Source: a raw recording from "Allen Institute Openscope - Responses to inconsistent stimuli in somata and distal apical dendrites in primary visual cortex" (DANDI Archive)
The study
The authors habituated head-fixed mice on a running disc to consistent visual sequences, then introduced inconsistent events over several imaging sessions. They ask how cell bodies and distal apical dendrites of layer 2/3 and layer 5 pyramidal neurons in primary visual cortex respond, and whether this changes with experience.

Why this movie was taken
It is one of 50 sessions, not chosen for what it shows, and may be uneventful. It films layer 2/3 cell bodies, 175 µm deep, in an awake 91-day-old female (Cux2-CreERT2;Camk2a-tTA;Ai93). Two-photon imaging shows GCaMP6f in grey, brighter when calcium rises with activity. Squares flow rightward (nasal to temporal) at 50 degrees/s throughout; from 19.7 to 23.7 s, 25% of them reverse direction. Recorded running velocity is 0 cm/s in every 2 s bin; mean pupil diameter is 0.40 to 0.49 mm. The clip lasts 47.57 s: 160 frames, about 0.3 s apart, each averaging 9 raw frames, so faster changes are blurred. It is a motion-corrected single plane with light smoothing, fixed contrast and no bleaching correction; it may be rotated or mirrored. Pixels are 0.781 µm (field about 387 by 391 µm).

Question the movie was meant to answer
Does fluorescence in these neurons change during the flow, and does the inconsistent period differ from the rest?

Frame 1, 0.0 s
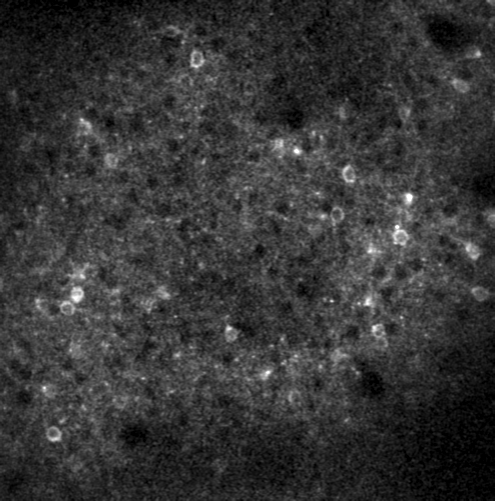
Layer 2/3 pyramidal neurons of primary visual cortex are sitting in a mostly quiet, sparsely bright state while squares flow steadily past a stationary mouse. These excitatory cells receive visual drive from layer 4 and feedback from higher areas, and spikes open voltage-gated calcium channels, so GCaMP6f brightens with firing and fades over some hundreds of milliseconds.

About two dozen cell bodies stand out, many as rings roughly 12 µm wide, because the sensor fills the cytoplasm but is largely kept out of the nucleus. The grainy haze between them is neuropil, the fine dendrites and axons of labelled cells. Small dark gaps are probably somata with little sensor or unlabelled cells, and the larger dark patches are probably blood vessels.

In the close-up, two neighbouring neurons are bright, one a clean ring and the other more filled. That fuller cell may be active, or may express more sensor or be cut off-centre; one frame cannot separate these.

The experiment asks whether reversing a quarter of the squares at 19.7 s drives these cells differently. In other studies, some layer 2/3 neurons respond to mismatches with expected input, though local motion alone could also excite direction-tuned cells. This frame provides the consistent-flow starting point.

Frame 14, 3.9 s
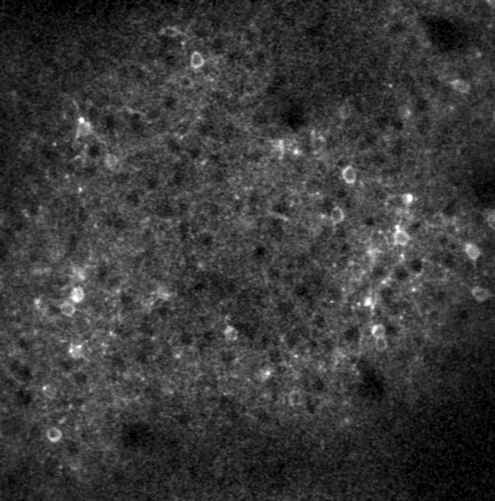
A few layer 2/3 cells and neurites raise calcium while most hold steady, the sparse activity expected when only some cells are driven by the consistent flow. At 0.9 s a string of bright beads with a curved stretch roughly 50 µm long lights below a steady ring-shaped cell, then vanishes by 1.2 s; the beads suggest an axon with boutons, though a thin dendrite is possible. From 0.9 to 1.5 s a smooth strand beside a pyramidal-shaped cell brightens in step with a body at the field edge, probably its parent soma.

The pyramidal-shaped cell itself rises by about a quarter from 3.3 to 3.9 s, with a bright spot at the base of a process that is probably a dendrite. At 3.9 s a faint soma below the bright pair becomes clearly brighter, by about half, probably from a short burst of spikes opening calcium channels. Thin processes sharpen elsewhere too, so a slight shift in depth could contribute.

The fuller cell of the pair stays steadily bright, longer than GCaMP6f takes to fade after a brief burst. High sensor content or sustained firing therefore fits better than one passing transient. These changes precede the reversal, so they belong to baseline variability.

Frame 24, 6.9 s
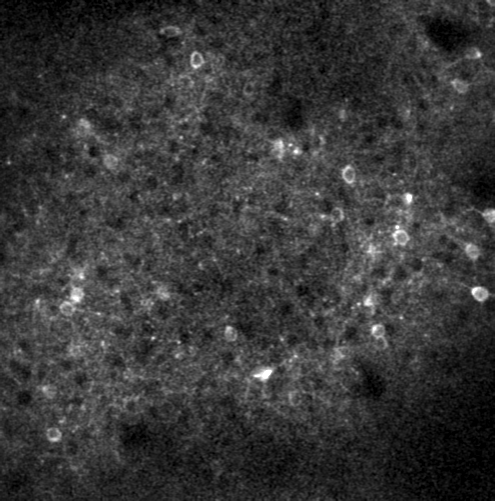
Individual layer 2/3 neurons fire in separate bouts while most of their neighbours stay near baseline. A soma at the field edge brightens at 4.8 s, dims by 5.4 s, then rises again at 6.0 s, peaks at 6.3 s and is falling by 6.9 s. Nearby rings hold their shape and brightness, so a depth shift is unlikely; two spike bursts, the second larger, fit better. A thin process lights with the soma, probably a dendrite in which back-propagating spikes open calcium channels.

Neurites fire repeatedly too. The smooth strand and its edge body brighten again from 4.5 to 5.1 s, and the beaded string below the ring-shaped cell returns at 5.4 s in the same pattern, as expected of one axon or dendrite active twice. Branches among the bright somata across the field also light at 4.8 s.

At 6.9 s an angular body flares strongly, and somata near the blood-vessel shadows also brighten, one with a visible process. Whether they share input or coincide by chance is unclear. The faint soma below the bright pair has faded by 4.5 s, fitting a brief burst. Flow is still consistent and the mouse stationary, so neither reversal nor running explains these transients.

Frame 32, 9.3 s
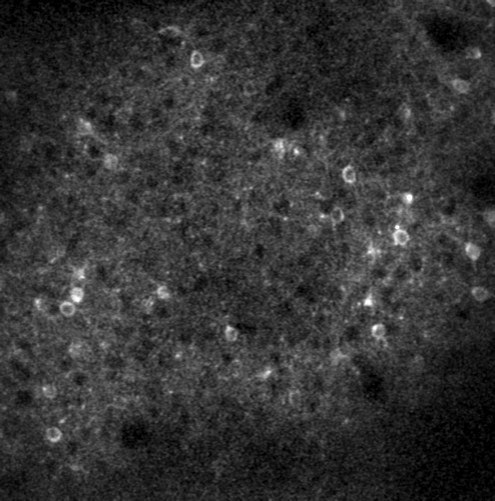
Layer 2/3 neurons keep taking turns firing rather than responding as a population, and this interval shows both the onset and the decay of individual bouts. At 7.2 s the faint soma below the stable bright pair, also active at 3.9 s, flares along with several short processes. By 7.8 s the processes are nearly lost while the soma still glows, and it is close to baseline by 8.1 s. Spikes probably back-propagated into its proximal dendrites, where a high surface-to-volume ratio helps clear calcium faster, although thin processes also drop into noise sooner.

The largest burst here comes at 8.7 s, when a dim soma beside the large edge vessel more than triples in brightness and lights processes on both sides. At 9.0 s another soma flares with curved processes and has largely dimmed by 9.3 s, which suggests a brief burst. The angular body fades over about 2 s with small re-brightenings, so it probably continued spiking.

The field-edge soma settles after its second rise. Neighbouring rings stay steady, arguing against movement. All of this is still consistent-flow baseline, against which any reversal response must be judged.

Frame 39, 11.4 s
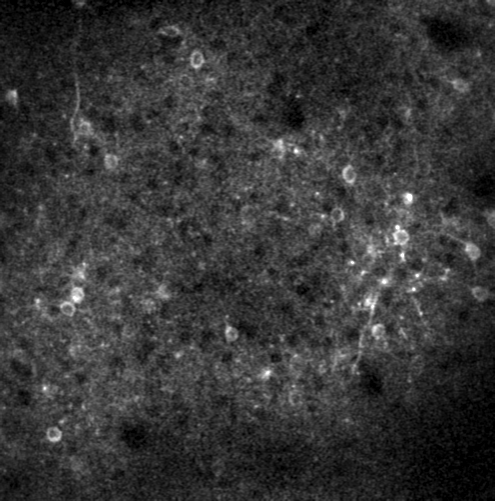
Calcium again rises along whole stretches of neurite, revealing parts of single cells that are hidden at rest. Near the cluster of bright somata, a tangle absent at 11.1 s lights up by 11.4 s: a roughly 70 µm process plus scattered bright points and short segments, in a pattern resembling a weaker event at 4.8 s. Such near-synchronous onset fits one neuron's branches crossing the imaging plane, filled with calcium by back-propagating spikes or a dendritic spike. No soma clearly flares with them, so the parent cell probably lies above or below the plane; a beaded axonal arbor remains possible.

The smooth process, now over 100 µm long, emerges more slowly, faint at 10.8 s and clear by 11.4 s. It runs toward a body at the field edge that brightens step by step with it, as in its two earlier events, so that body is probably its parent and the build-up suggests continued spiking. Another edge soma brightens abruptly at 11.1 s. Neighbouring rings stay steady, so a depth shift is unlikely, and the flow is still consistent.

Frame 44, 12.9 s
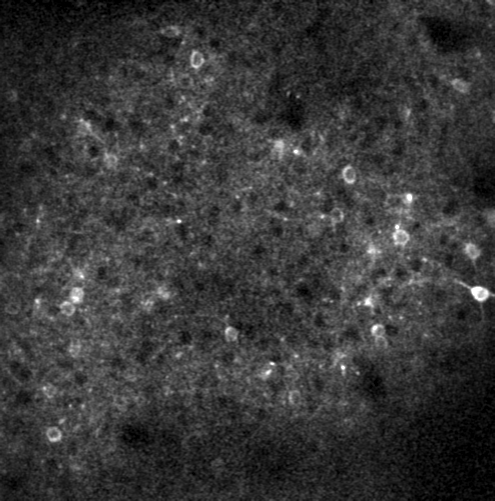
One layer 2/3 neuron fires strongly just as the previous neurite signals have cleared. The tangle near the bright somata has largely disappeared by 11.7 s, and an edge soma that was bright at 11.4 s has dimmed steeply. The long smooth process also drops at once, while the body at its end takes until about 12.0 s to fall to a third of its peak. Thin branches clear calcium quickly and sink into noise sooner than a soma, so this fits a short run of spikes ending. Most ring-shaped somata remain steady, which makes a depth shift an unlikely cause.

At 12.9 s, the field-edge soma that burst twice around 5 to 6 s, only slightly raised at 12.6 s, flares to about three times its resting level. It lights a thick process toward the bright cluster and a thinner one on another side. Its neighbours do not rise with it, so a cell-specific spike burst that back-propagates into its dendrites is likely. A fainter strand continues toward the cluster, perhaps the same dendrite. Flow remains consistent, making this further baseline activity.

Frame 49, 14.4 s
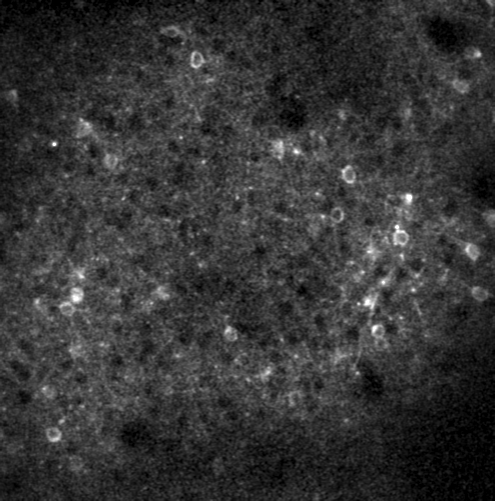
Layer 2/3 neurons keep firing in brief, separate bouts, and one set of branches is recruited twice. The edge soma that flared at 12.9 s dims steeply by 13.2 s and loses most of its lit dendrites, fitting a short burst. The fuller cell of the bright pair across the field climbs to a peak at 13.8 s and is back near its earlier level by 14.1 s, so its steady glow probably reflects high sensor content with bursts on top. At 14.1 s the soma beside the large edge vessel, which burst at 8.7 s, lights a straight process, which is gone at 14.4 s.

Near the bright cluster, neurites light weakly at 13.5 s, fade, then return about as strongly at 14.4 s, tracing a path of roughly 80 µm toward a vessel shadow. This resembles the 11.4 s tangle and favours repeated activation of one neuron, with no clear parent soma in the plane. A row of beads there at 14.1 s is probably an axon with boutons. Nearby rings hold steady, and flow is still consistent.

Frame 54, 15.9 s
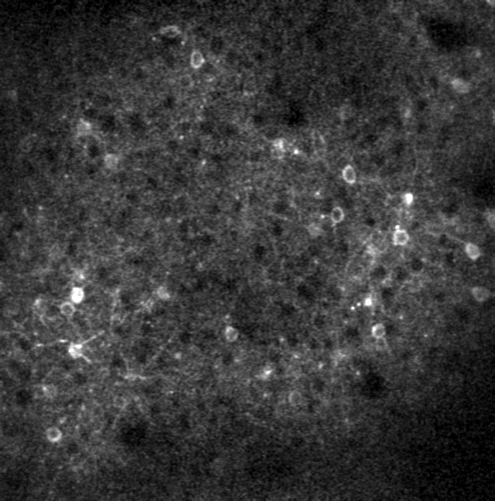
Two neighbouring layer 2/3 neurons fire strong bursts in quick succession, while the ring-shaped cell between them holds steady, so the drive is cell-specific. The fuller cell of the bright pair flares at 15.6 s, saturating the display, then partly dims by 15.9 s. Its larger second burst supports transients riding on a high resting signal.

At 15.9 s the soma below the pair, faint at 15.6 s, lights up with at least three radiating processes up to about 30 µm long. These are probably basal dendrites invaded by back-propagating spikes. This appears to be the cell that flared at 7.2 s, so it is intermittently active. Fainter neurites appear up to roughly 60 µm away and could be its farther branches or another cell's. The 0.3 s lag between the somata does not show that one drives the other.

Near the bright cluster, the recruited neurites mostly fade by 15.0 s, as expected after a brief event. Flow is still consistent, so baseline already includes strong bursts.

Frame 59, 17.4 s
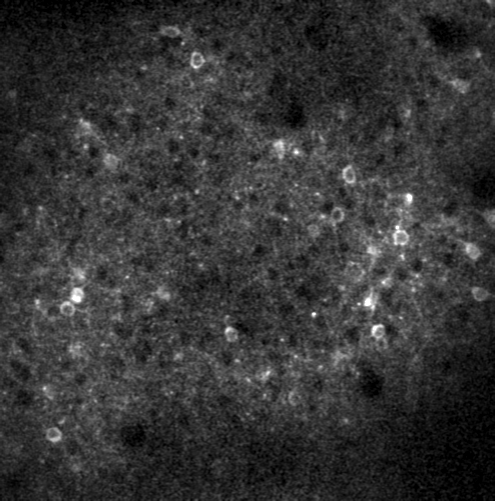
The fuller cell of the bright pair fires its strongest burst yet, and calcium spreads through much of its visible dendritic tree. At 16.2 s its soma saturates the display and branches radiate in several directions, one traceable for about 60 µm and detached segments lying up to roughly 100 µm away. Back-propagating spikes probably open calcium channels along these dendrites. The branches are almost gone by 16.5 s, while the soma stays saturated and returns toward its resting glow only by 17.4 s; its larger volume clears calcium more slowly. The touching ring-shaped cell remains steady, again arguing against movement.

The soma below fades by 16.5 s. One faint neurite seen with it at 15.9 s persists as its own processes vanish, so that branch may belong to the fuller cell.

At 16.2 s the soma beside the large edge vessel, which burst at 14.1 s, again lights straight processes, largely dimming by 16.8 s. Near the bright cluster, the recurrent neurites brighten modestly at 17.4 s together with a compact body, another recruitment of the arbor seen at 11.4, 13.5 and 14.4 s. Flow is still consistent.

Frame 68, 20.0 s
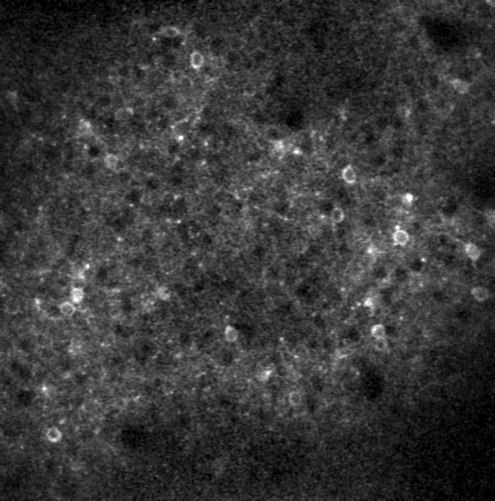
Layer 2/3 neurons fire a last cluster of bouts and then quieten as the inconsistent flow begins, and no population-wide response has followed in the first 0.3 s. At 17.7 s the soma below the bright pair bursts again, rising by about 70% with its proximal processes lit, only 1.8 s after its burst at 15.9 s; it is near baseline by 18.3 s. The fuller cell of the pair shows a small rise at 18.0 s, then settles to its resting glow. Near the bright cluster, an angular soma peaks at 18.0 s as the recurrent neurites around it light, and both decline from 18.3 s, fitting a burst that ended before the reversal.

A curved, beaded neurite, roughly 50 µm long, lights below a steady ring-shaped cell, faintly at 19.4 s and clearly at 19.7 s. By 20.0 s most of it has dimmed, leaving a bright bead. It is the same string that lit at 0.9 and 5.4 s, so although its timing matches the reversal, it needs no flow change. It was also already rising before the reversal could reach cortex. An axon with boutons fits its beads best, and its parent is not apparent.

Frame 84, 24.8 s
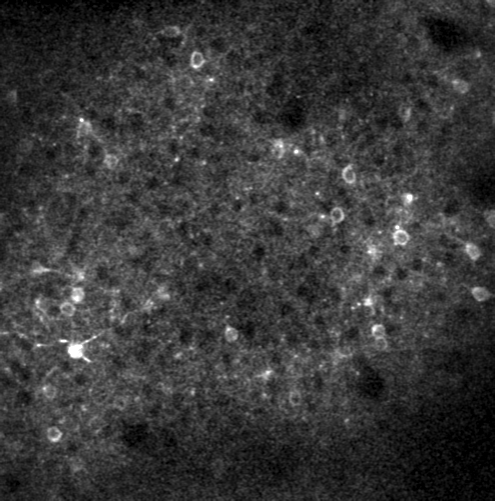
Layer 2/3 stays sparsely active through the inconsistent flow, with no visible population-wide rise, and its strongest burst here comes after consistent flow returns. During the reversal an edge soma rises at 20.3 s and the beaded neurite relights at 20.6 s. A ring-shaped cell near a vessel shadow, at rest until now, more than doubles in brightness at 21.2 s. An edge soma on the opposite side flares at 21.5 s and again at 23.0 s, and the arbor near the bright cluster lights at 21.8 and 22.7 s. The reversed squares could have driven any of these, above all the ring-shaped cell, but most had fired similarly in baseline, and one presentation cannot tell these apart.

After 23.7 s the bouts continue. At 24.2 s the pyramidal-shaped cell and a small triangular body near the bright pair brighten, the latter with a process tapering toward the pair; at 24.5 s another steady ring-shaped cell doubles. At 24.8 s, 1.1 s after consistent flow returned, the soma below the pair saturates, with dendrites traceable for up to about 60 µm. Neighbours hold steady, so back-propagating spikes explain this better than movement. That cell also flared at 7.2, 15.9 and 17.7 s, which favours recurring activity over a specific response to the flow change.

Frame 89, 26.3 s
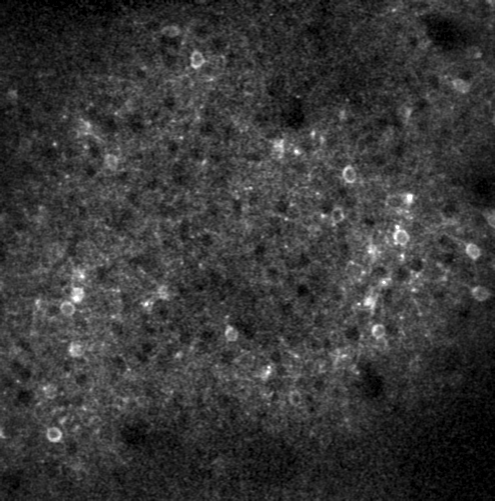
Two nearby layer 2/3 neurons now burst within the same 0.3 s frame, 2 s after consistent flow returned. The soma below the bright pair loses most of its dendritic signal by 25.1 s and has lost well over half its peak rise by 25.4 s, though it is still clearly above baseline. It flares again at 25.7 s along the same proximal dendrites, so this is a second burst rather than slow decay. The fuller cell of the pair flares with it, as does a star-shaped body about 15 µm away with radiating processes. That body stayed at rest during the fuller cell's stronger burst at 16.2 s, when much of its dendritic tree was lit, so it is more likely a third neuron than one of its branch points. All are dimming by 26.0 s, and the touching ring-shaped cell stays steady, arguing against movement.

The coincidence could reflect shared input or chance; each averaged frame is too slow to order the spikes. At 26.3 s, neurites near the bright cluster light up again, another recruitment of that arbor. Similar events filled baseline, so the flow change need not be the cause.

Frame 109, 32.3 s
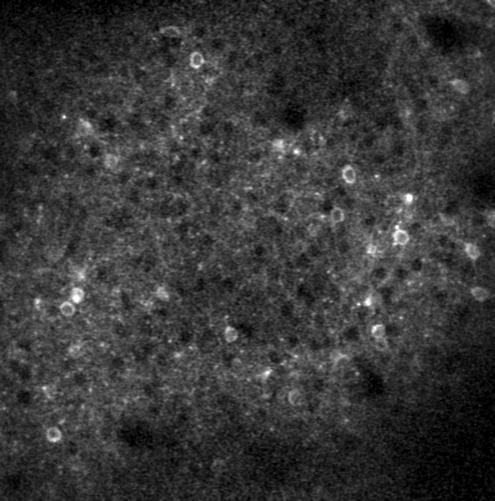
Layer 2/3 neurons keep firing overlapping bouts about 2.5 to 9 s after consistent flow returned, and no population-wide change appears. The soma below the pair bursts again at 26.6 s and is faint by 27.2 s, then flares with its proximal processes at 29.3 s, its fourth burst since 24.8 s. It fired in runs in baseline too, at 15.9 and 17.7 s, so this clustering cannot be tied to a single flow change. The fuller cell peaks at 28.1 and 31.7 s.

The arbor near the bright cluster is lit again at 26.6 and 28.4 s, and more weakly at 29.3 and 29.9 s, fading between, while the beaded neurite across the field relights at 29.6 s. Two opposite edge somata burst a frame apart, one at 29.6 s with a dendrite pointing toward the cluster and the other at 29.9 s. An angular soma rises at 28.7, 30.2 and 31.1 s.

At 31.4 s a roughly 45 µm curved process lights with a bright swelling 6 to 7 µm wide, and both are almost invisible by 32.3 s. The swelling is small for a soma, so this is probably a dendrite whose thicker part, or the edge of its soma, crosses the plane. Neighbouring rings stay steady, which argues against movement.

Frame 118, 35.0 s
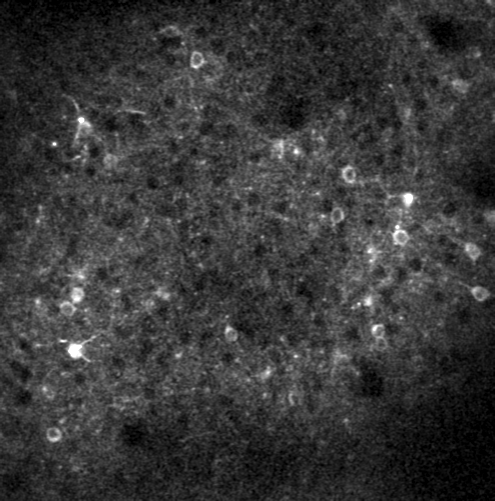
Several layer 2/3 neurons burst separately and then overlap at 35.0 s, more than 11 s after consistent flow returned. The soma below the bright pair flares with dendrites at 32.6 to 32.9 s and falls to about a third above baseline by 33.2 s. It saturates with radiating dendrites at 33.8 s and again at 35.0 s, staying well above baseline between, so it fires a run of three bursts in about 2.5 s. These follow four bursts since 24.8 s, but slow drift in its excitability or input explains the clustering as well as the flow change does.

The triangular body near the pair lights at 32.6 s, and the swelling with the curved process seen at 31.4 s returns at 33.5 s. The pyramidal-shaped cell farther up that side brightens modestly at 32.9 s, then at 35.0 s lights a curved dendrite; a separate segment about 40 µm away could be another branch. Across the field, a soma in the bright cluster and an edge soma also brighten, each with a process. Steady rings argue against movement. The overlap could reflect shared input or chance, but the whole population is not recruited.

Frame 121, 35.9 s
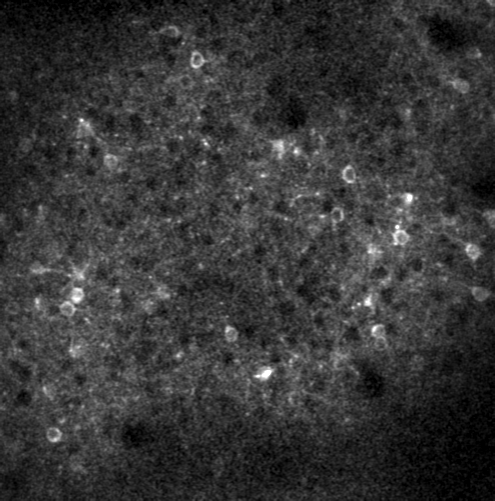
The layer 2/3 neurons that overlapped at 35.0 s fall silent at different rates while another takes over, so the overlap did not grow into a population event. The soma below the bright pair loses its saturated glow and radiating dendrites by 35.3 s and is faint by 35.9 s, fitting a brief volley with fast clearance from thin branches. The pyramidal-shaped cell's lit dendrite is also gone by 35.3 s, and the soma in the bright cluster drops almost to baseline in that same step. The edge soma keeps most of its smaller rise at 35.3 s and fades by 35.6 s.

At 35.9 s an angular body flares abruptly from its resting level while nearby rings hold steady, so a new spike burst is likely. The triangular body near the pair brightens too, and lights a process about 30 µm long that tapers toward the star-shaped body. The star-shaped body itself does not rise, so this process is probably the triangular neuron's own dendrite passing close to it. Flow has been consistent for 12 s, so this looks like ongoing sparse activity.

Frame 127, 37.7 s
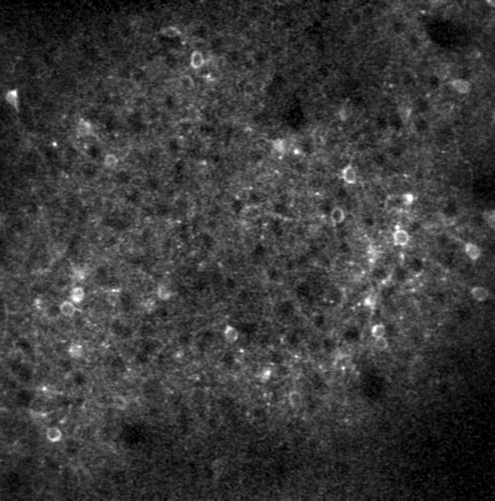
Layer 2/3 neurons pass through about 1.5 s of relative quiet, then an edge soma and a recurrent set of branches light up within the same 0.3 s frame. At 37.7 s the triangular soma at the field edge, inconspicuous at 37.4 s, flares with a short tapering process. It is the cell that burst at 11.1, 21.5 and 29.9 s, so it fires intermittently under both flow conditions. This is probably a spike burst invading a proximal dendrite, since rings elsewhere hold their place.

Near the bright cluster, short branches and beads light together over several tens of micrometres, resembling the earlier tangle and suggesting another recruitment of that arbor. Its parent soma is still not evident. Fine segments also sharpen elsewhere, so a small depth shift could add to the neurite signal.

The angular body flickers but stays raised until 37.4 s and is clearly dimmer at 37.7 s, longer than a brief transient usually lasts, so it probably kept spiking. The other triangular body, near the pair, loses its process by 36.2 s and shows it again at 36.5 s, probably a second small burst. Flow has been consistent for 14 s, so these overlaps again need no stimulus change.

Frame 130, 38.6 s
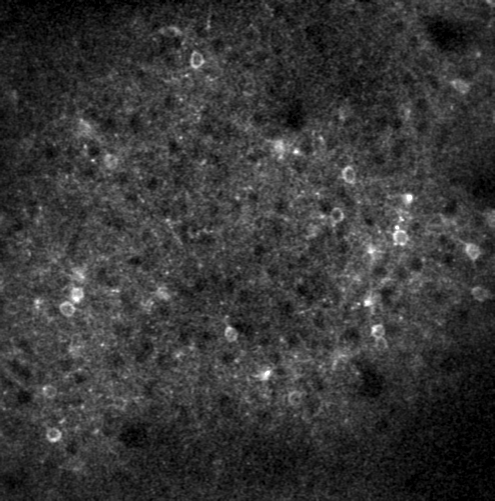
Layer 2/3 neurons that lit up together at 37.7 s fall quiet at different rates while another bursts, so that overlap was brief. The triangular edge soma has lost about half its rise by 38.0 s and is nearly invisible by 38.3 s, fitting a short volley whose calcium is quickly cleared. The arbor near the bright cluster is still lit at 38.0 s but has largely faded by 38.6 s, leaving two compact bodies glowing.

The angular body, probably the one active until 37.4 s, reaches its resting level at 38.0 s, then flares with a short process at 38.3 s and is weaker by 38.6 s. Renewed spiking fits better than slow decay, though rings change outline slightly at 38.0 s, so movement may exaggerate the dip.

Near the pair, the triangular body brightens at 38.0 to 38.3 s and relights its roughly 30 µm process toward the star-shaped body, without a clear rise in that body or in the fuller cell. This again favours a separate neuron firing on its own. Flow remains consistent, and no population-wide rise appears.

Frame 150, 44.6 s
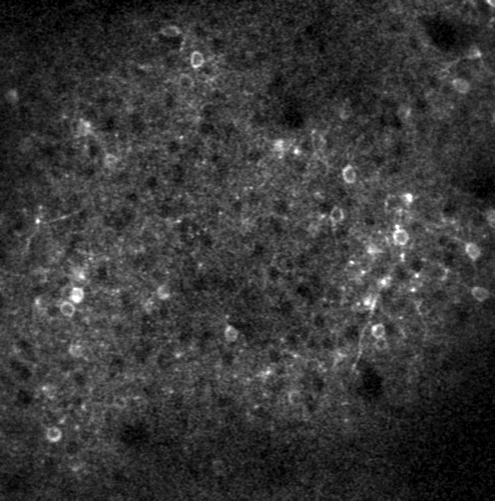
One set of branches near the bright cluster is recruited at least twice, while other layer 2/3 neurons fire separate bouts. The same beads and a process running roughly 70 µm to the vessel shadow light at 39.5 s, are gone by 40.7 s, and return at 44.3 to 44.6 s with more bright points. This repeated geometry strengthens the case for one neuron with a parent outside the plane, filled by back-propagating or dendritic spikes. Nearby rings hold steady, so movement is unlikely to explain it.

Between these events, the triangular edge soma bursts at 39.2 s. The fuller cell of the pair saturates at 40.7 s, is nearly back to its resting glow at 41.3 s, and rises again at 41.6 s, suggesting two bursts. A compact body in the cluster lights several short processes at 41.3 s, and a distant ring rises with it to a peak at 41.6 s. The triangular body near the pair flares alone with its tapering process at 44.0 s.

At 44.6 s, a bright point across the field joins two thin branches about 25 to 30 µm long, probably a dendritic fork, and a soma by the large vessel lights a process. These overlaps occur 21 s after consistent flow returned, so they need no stimulus change.

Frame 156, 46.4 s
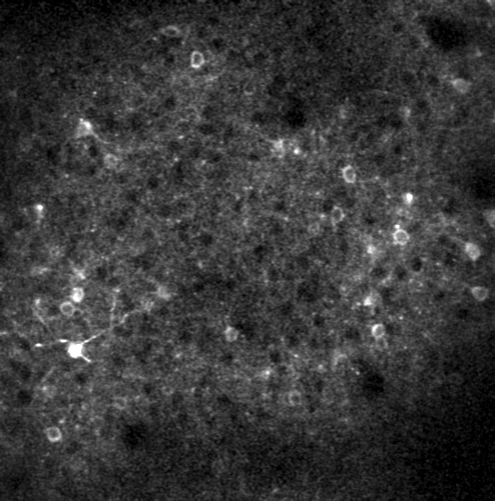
Layer 2/3 neurons around the bright pair fire one after another, ending with a strong burst in the soma below the pair. That soma stays faint until 46.1 s, then saturates at 46.4 s along with several dendrites, one branching and traceable for about 70 µm. Such a sudden fill fits a volley of spikes back-propagating through the tree. The pyramidal-shaped cell farther up that side brightens by nearly half in the same frame and lights a process. The ring-shaped cell nearby stays steady, so movement is unlikely.

Before this, the fuller cell of the pair peaks around 45.2 to 45.5 s. The triangular body beside the star-shaped one lights with its tapering process at 45.2 s, nearly vanishes at 45.5 s, and returns at 45.8 to 46.1 s, suggesting two more bursts after 44.0 s. The curved process of roughly 40 µm seen at 31.4 and 33.5 s flashes at 46.1 s and is lost by 46.4 s, while the bright body at its end persists, perhaps because a thicker structure clears calcium more slowly.

The arbor near the bright cluster and the dendritic fork have largely faded by 44.9 s. Flow has been consistent for over 22 s, so recurrent bursting continues without a stimulus change.

